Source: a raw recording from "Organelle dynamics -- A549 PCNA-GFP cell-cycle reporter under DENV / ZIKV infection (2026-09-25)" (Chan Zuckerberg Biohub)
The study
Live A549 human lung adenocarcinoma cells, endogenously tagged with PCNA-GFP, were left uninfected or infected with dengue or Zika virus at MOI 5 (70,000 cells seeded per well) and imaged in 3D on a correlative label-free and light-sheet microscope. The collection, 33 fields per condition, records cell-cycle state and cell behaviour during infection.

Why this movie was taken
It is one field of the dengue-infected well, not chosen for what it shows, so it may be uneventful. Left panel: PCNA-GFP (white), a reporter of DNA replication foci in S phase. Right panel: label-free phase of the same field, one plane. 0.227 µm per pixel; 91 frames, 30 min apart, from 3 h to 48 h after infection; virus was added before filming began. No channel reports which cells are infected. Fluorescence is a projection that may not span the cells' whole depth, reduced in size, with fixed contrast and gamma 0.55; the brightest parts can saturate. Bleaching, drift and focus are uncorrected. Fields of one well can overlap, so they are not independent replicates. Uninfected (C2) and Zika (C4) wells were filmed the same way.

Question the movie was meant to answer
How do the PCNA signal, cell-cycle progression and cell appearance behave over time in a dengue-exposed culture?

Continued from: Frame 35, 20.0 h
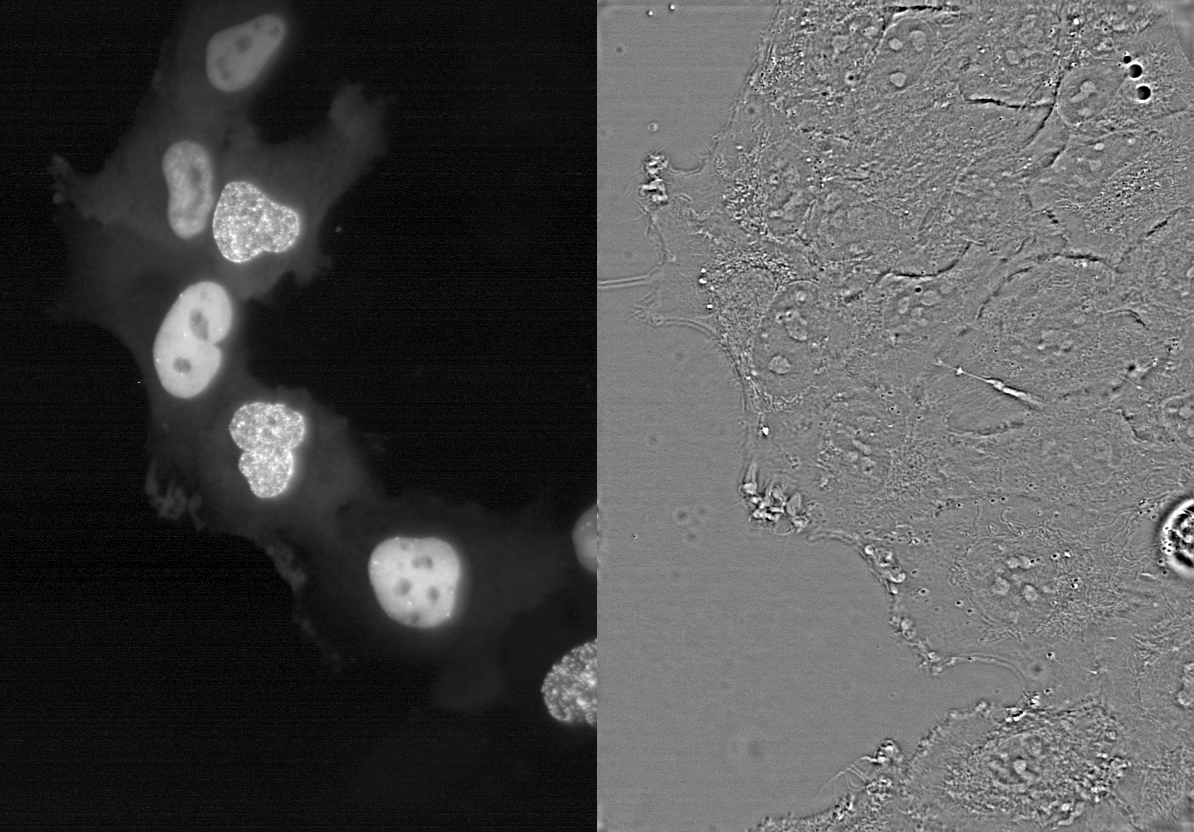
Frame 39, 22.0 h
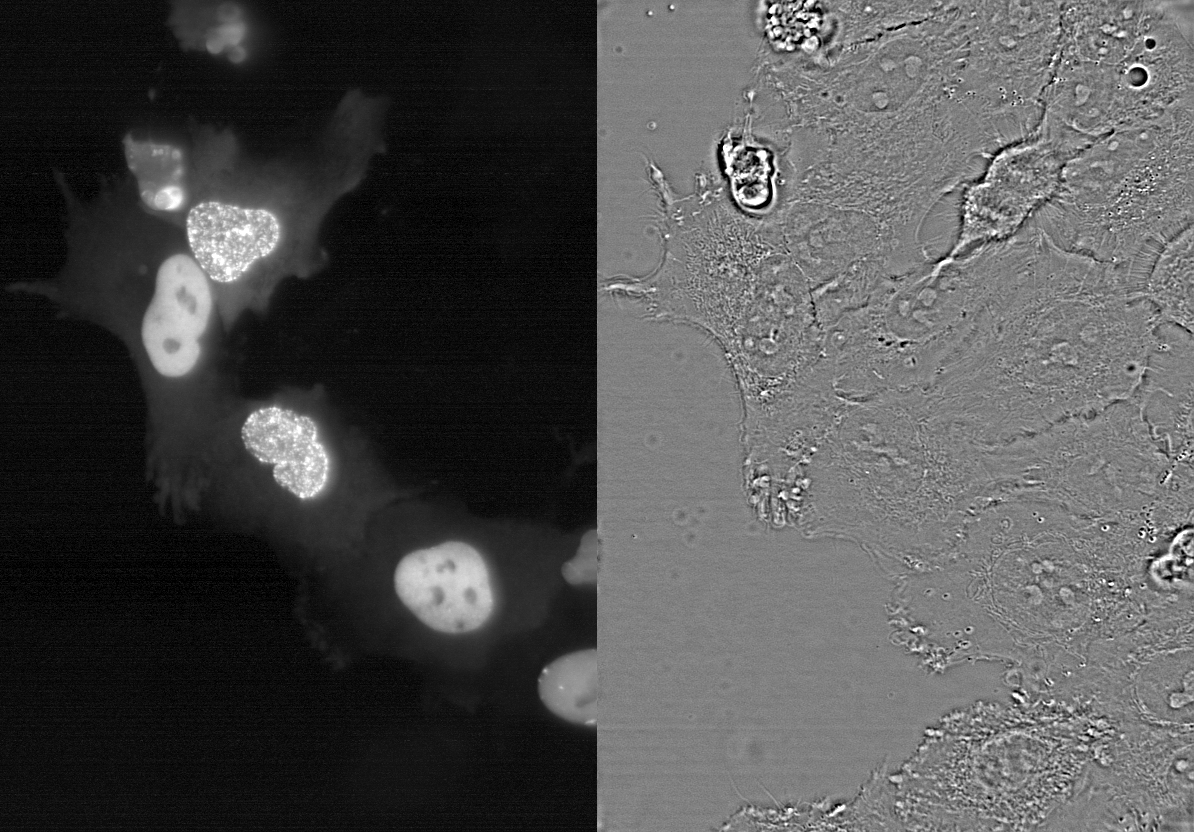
Two PCNA-GFP cells now die, probably the sisters of the second pair, about 13 h after they were born. In the grainy, S-phase one, the nucleus breaks into rounded PCNA-containing bodies within half an hour (20.5 h) as the cell blebs violently, then shrinks. The smooth-nucleus cell is intact at 21.0 h and is a similar cluster of blebs at 22.0 h. This sequence fits apoptosis. Sisters often die close together because they inherit similar levels of death regulators; dengue could have triggered it, but infection is unmarked and uninfected controls are needed.

Other cells continue cycling. The lower-right nucleus holds coarse late foci until 21.5 h and releases nearly all its PCNA by 22.0 h, ending S phase or pausing. The lobed sisters still replicate, the upper with larger clusters. The central and margin nuclei lose their last spots by about 21 h without dividing, so the suspected repair sites were not permanent.

The rounded right-edge cell breaks up into lobes without forming daughter nuclei, supporting death. An interior cell without detectable GFP retracts at 22.0 h, its fate open.

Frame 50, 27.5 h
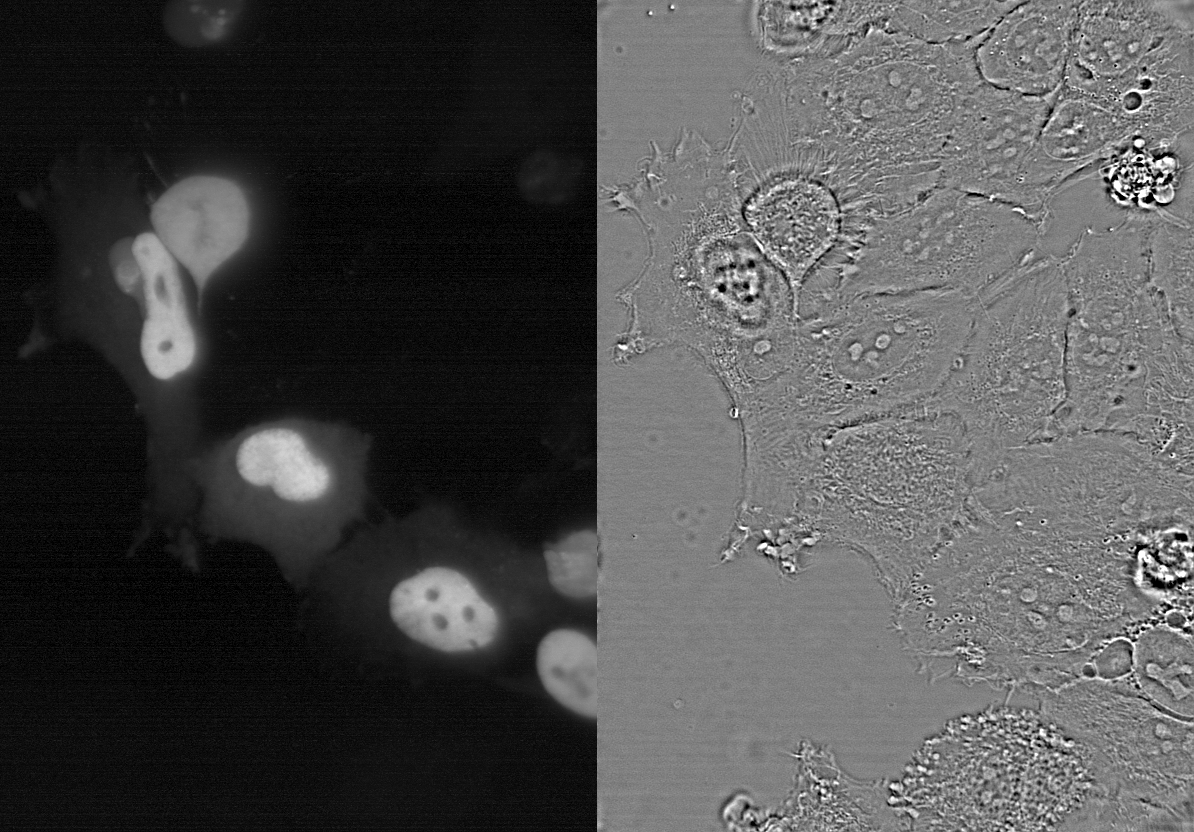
The lobed sisters both finish S phase, and the upper one enters mitosis. Their PCNA foci become larger and more distinct through 24.5 h, as expected late in replication; the clamp is nearly all released by 25.0 h in the upper nucleus and by 25.5 h in the lower. S phase thus took about 12 h. At 27.5 h the upper cell has rounded with PCNA throughout, signalling envelope breakdown, so its G2 was about 2.5 h. Its sister's dark nucleoli disappear and its nucleus turns mottled, probably prophase.

The central, margin and lower-right nuclei stay smooth and undivided about 14, 7 and 5 h after S phase, so G2 delay is cell-specific; the lower-right cell had truly finished.

Cells without detectable GFP divide as well. The interior cell that retracted at 22.0 h is replaced by two flat neighbours with many small nucleoli by 23.0 h, so it was probably in mitosis. At 23.5 h another interior cell has become two rounded halves, and the granular lower-edge cell, rounded at 23.0 h, is two bodies parted by a cleft. A different interior cell dies at 23.5 h, becoming a persistent cluster of blebs. The apoptotic remnant near the margin nucleus fades by 27.0 h but shows a PCNA lobe again at 27.5 h, so its clearance is not established.

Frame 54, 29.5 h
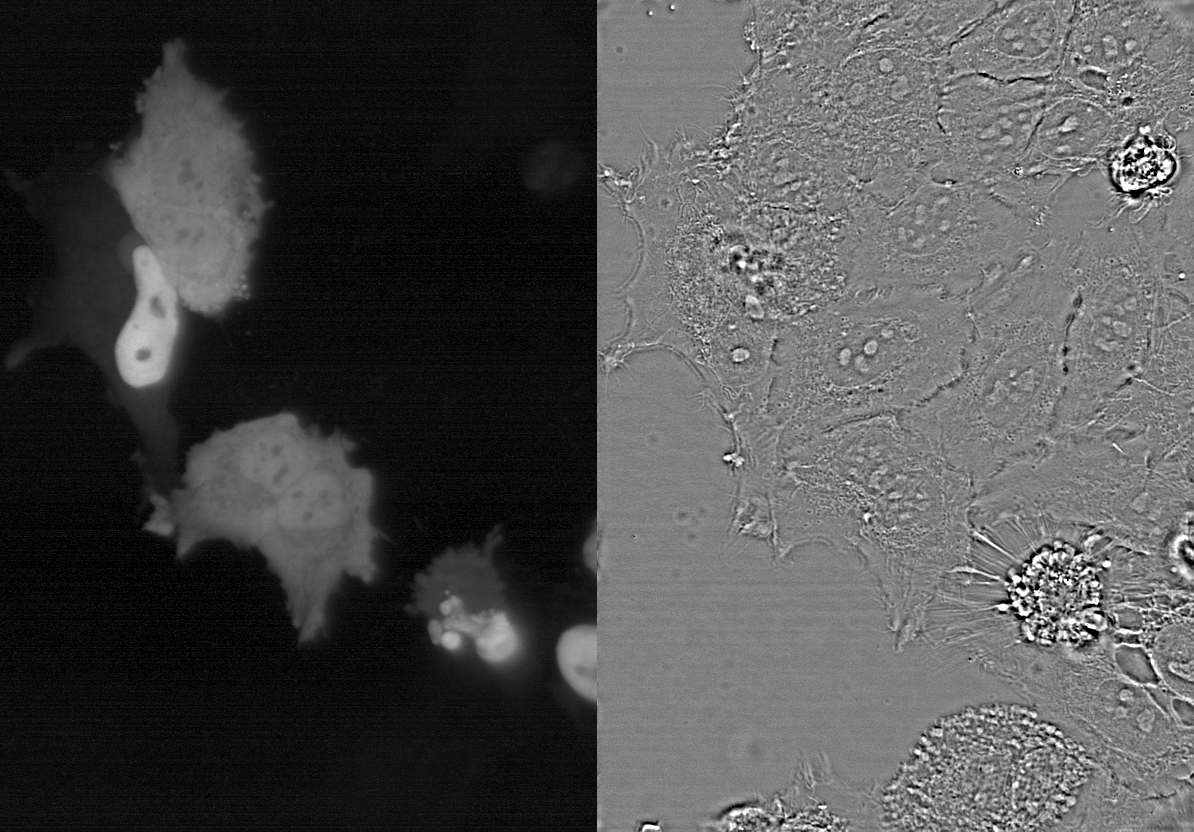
The lobed sisters divide almost together, while a neighbour that had stalled after S phase dies. The upper sister, rounded at 27.5 h, is two cells by 28.0 h. The lower passes from a mottled nucleus to a cleaving, blebbing cell in that same half hour, confirming the prophase call and a G2 of about 2.5 h. Both pairs then flatten. By 29.5 h the lower daughters' nuclei are oval with dark nucleoli and only slightly brighter than the cytoplasm, so PCNA import is just beginning. Lobed nuclei have therefore not prevented a full cycle.

The smooth nucleus beside them, the central one, is intact at 29.0 h. By 29.5 h it has broken into PCNA-containing bodies and the cell has contracted, leaving retraction fibres. This fits apoptosis from interphase, with no mitotic rounding seen. Unrepaired replication damage or dengue could be responsible, but neither is marked.

The apoptotic remnant comes to lie against the margin nucleus, which hides most of it. A pale PCNA lobe still shows beside that nucleus at 29.5 h, so the remnant has not been cleared.

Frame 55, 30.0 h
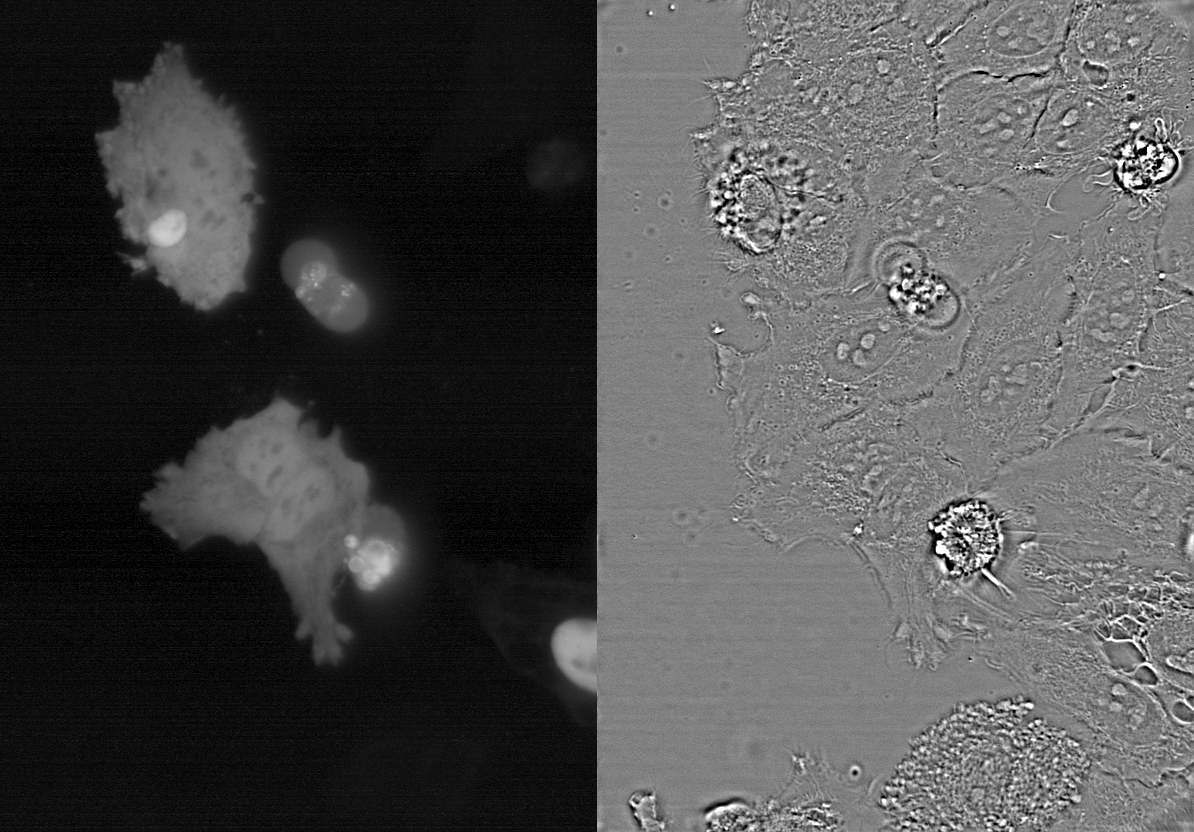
The margin cell, which had stayed undivided for about 10 h after S phase, now collapses and probably dies from interphase. Its smooth PCNA-rich nucleus and thin lamella are both lost within half an hour. A small, compact PCNA-bright body within a ring of granules has appeared beside the upper daughters, and is probably its condensed nucleus. A second, two-lobed body with dim PCNA and small bright clumps lies on the cells further inside the island. Its smooth, pale lobes look like an older corpse, and its PCNA signal is close to that of the earlier apoptotic remnant, which is no longer against the margin nucleus. That remnant was therefore probably dislodged as the cell beneath it contracted, not engulfed, although no frame catches the move.

The neighbour that died at 29.5 h shrinks into a tighter cluster and shifts against the lower daughters. Two cells stalled after S phase have thus been lost close together, hinting that G2 arrest preceded death; dengue remains unproven.

Both daughter pairs spread toward the vacated margin, their nuclei still only slightly brighter than cytoplasm. The lower-right nucleus remains smooth.

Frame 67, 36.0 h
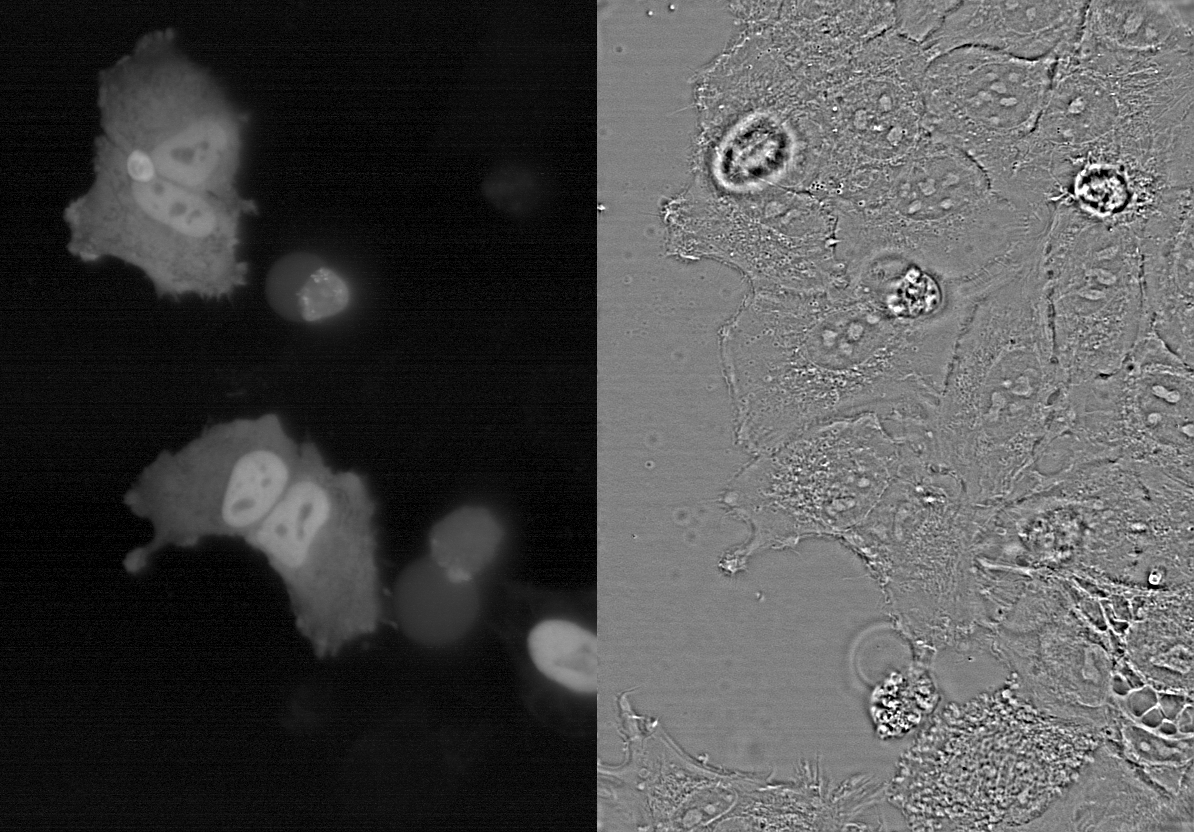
The four new daughters settle into G1 while the nearby corpses degrade. In the lower pair PCNA-GFP rises steadily in smooth, oval nuclei, and in the upper pair it becomes distinctly nuclear only by about 33 h. This fits nuclear import and reassembled nucleoli. None has S-phase foci eight hours after birth, so their G1 already exceeds the roughly 6 h of their parents'.

The corpse beside the lower pair loses most of its bright PCNA bodies by 33.5 h and balloons into pale, smooth lobes, probably swelling toward secondary necrosis; retained GFP suggests its membrane has not fully ruptured. The two-lobed corpse keeps its PCNA clumps, so clearance is slow. The body on the upper daughters condenses from a granule ring to a compact oval, supporting a dying cell's remains. A ballooned corpse with little GFP appears beside the granular cell at 36 h, perhaps drifted in.

The lower-right nucleus remains smooth and undivided 14 h after S phase, consistent with G2 arrest, but alive. A neighbour without detectable GFP contracts inside retraction fibres at 35.0 h and is flat by 35.5 h, possibly mitosis, though two daughters are not clear.

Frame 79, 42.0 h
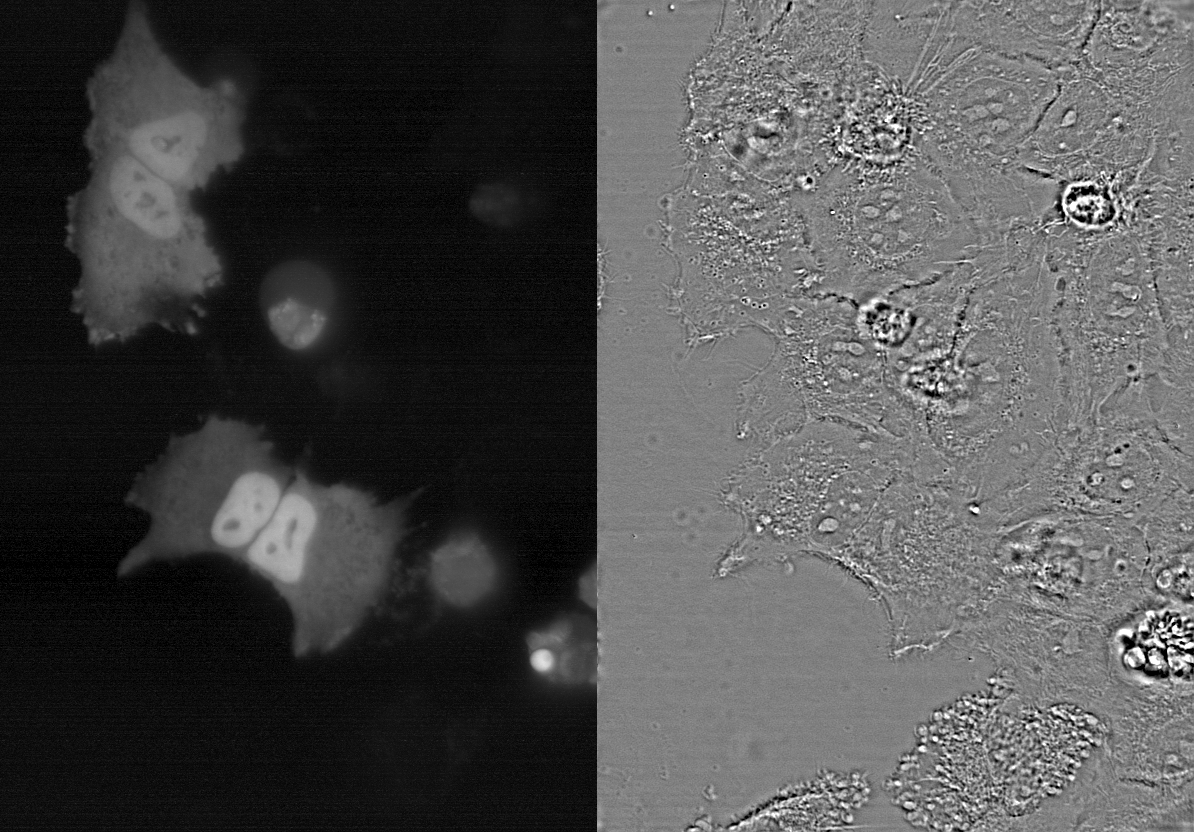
The lower-right cell, undivided since its S phase ended near 22 h, now dies. Its nucleus is smooth at 39.0 h, shrunken and bright at 40.0 h, and broken into PCNA-rich pieces by 40.5–41.0 h, with a pale bleb alongside. This fits apoptosis, with no division seen first. It is the third stalled post-S cell lost, strengthening the link between probable G2 arrest and death but not dengue's role. Large vacuoles, apparently in this cell, preceded its collapse.

All four daughters stay smooth and spread, still without foci 14 h after birth, over twice their parents' G1. A prolonged G1 or arrest, perhaps p53/p21-driven, is plausible; in RPE1 cells sisters inherit similar p21 and can arrest together [PMC5364389].

Mitosis has not stopped in the culture. An interior cell without detectable GFP rounds into a sphere at 39.0 h, pulling free of its retraction fibres, and is flat again by 40.0 h, so it probably divided. Higher in the island, another unlabelled cell retracts at 39.5 h into a granular body with radiating fibres, probably a death.

The corpse beside the lower pair gradually loses GFP from one lobe by about 38 h, suggesting slow leakage. The PCNA body on the upper daughters shifts off them at 40.5 h, as its phase-dense oval breaks down, and fades by 42.0 h.

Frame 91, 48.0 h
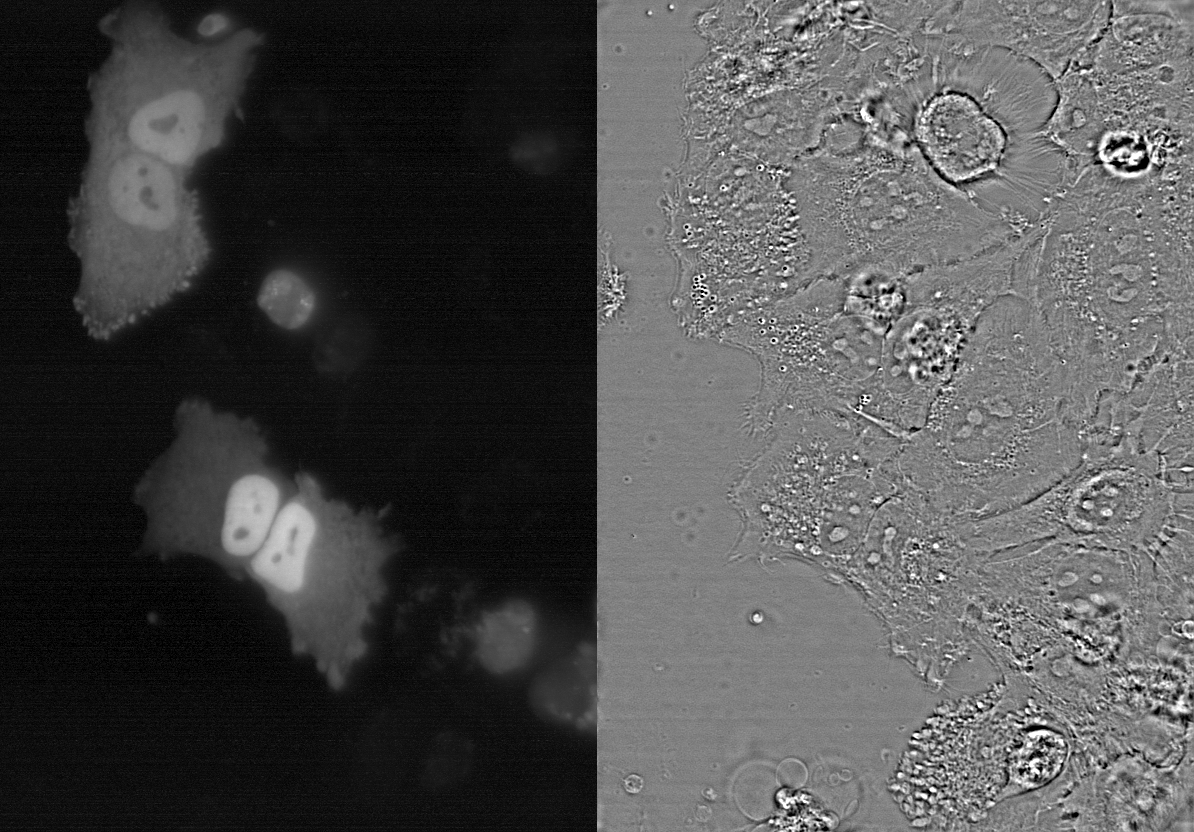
The four PCNA-GFP daughters finish the movie undivided and not replicating. Their PCNA stays diffuse around dark nucleoli, with no foci 20 h after birth, more than three times their parents' G1. The two pairs differ, though. Nuclear PCNA in the lower pair has roughly doubled since 30 h, whereas in the upper pair it has stayed nearly flat and little above cytoplasm. PCNA falls on cell-cycle exit in several cell types, though not in HeLa [PMC5464964], so the lower pair looks more like a long G1 and the upper more like arrest; neither is proven. All four remain spread and alive. The upper pair's vesicles become more conspicuous in phase, perhaps lipid droplets or lysosomes, though focus may contribute.

Corpses keep degrading: the inner one loses its GFP-filled bleb by 45.0 h but keeps its PCNA clumps, while the lower-right cell's brightest body is gone by 46.0 h, through rupture or drift out of view.

At the lower edge, a spread granular cell retracts by 43.0 h, then balloons into pale blebs by 48.0 h, fitting death with late membrane failure. A compact refractile body replaces part of the other granular cell, or its sister, by 45.5 h, probably another death. An upper interior cell without detectable GFP loses its nucleoli at 47.5 h and rounds at 48.0 h with radial retraction fibres, fitting mitotic entry, but filming ends before division. Dengue's role remains untested without an infection marker.

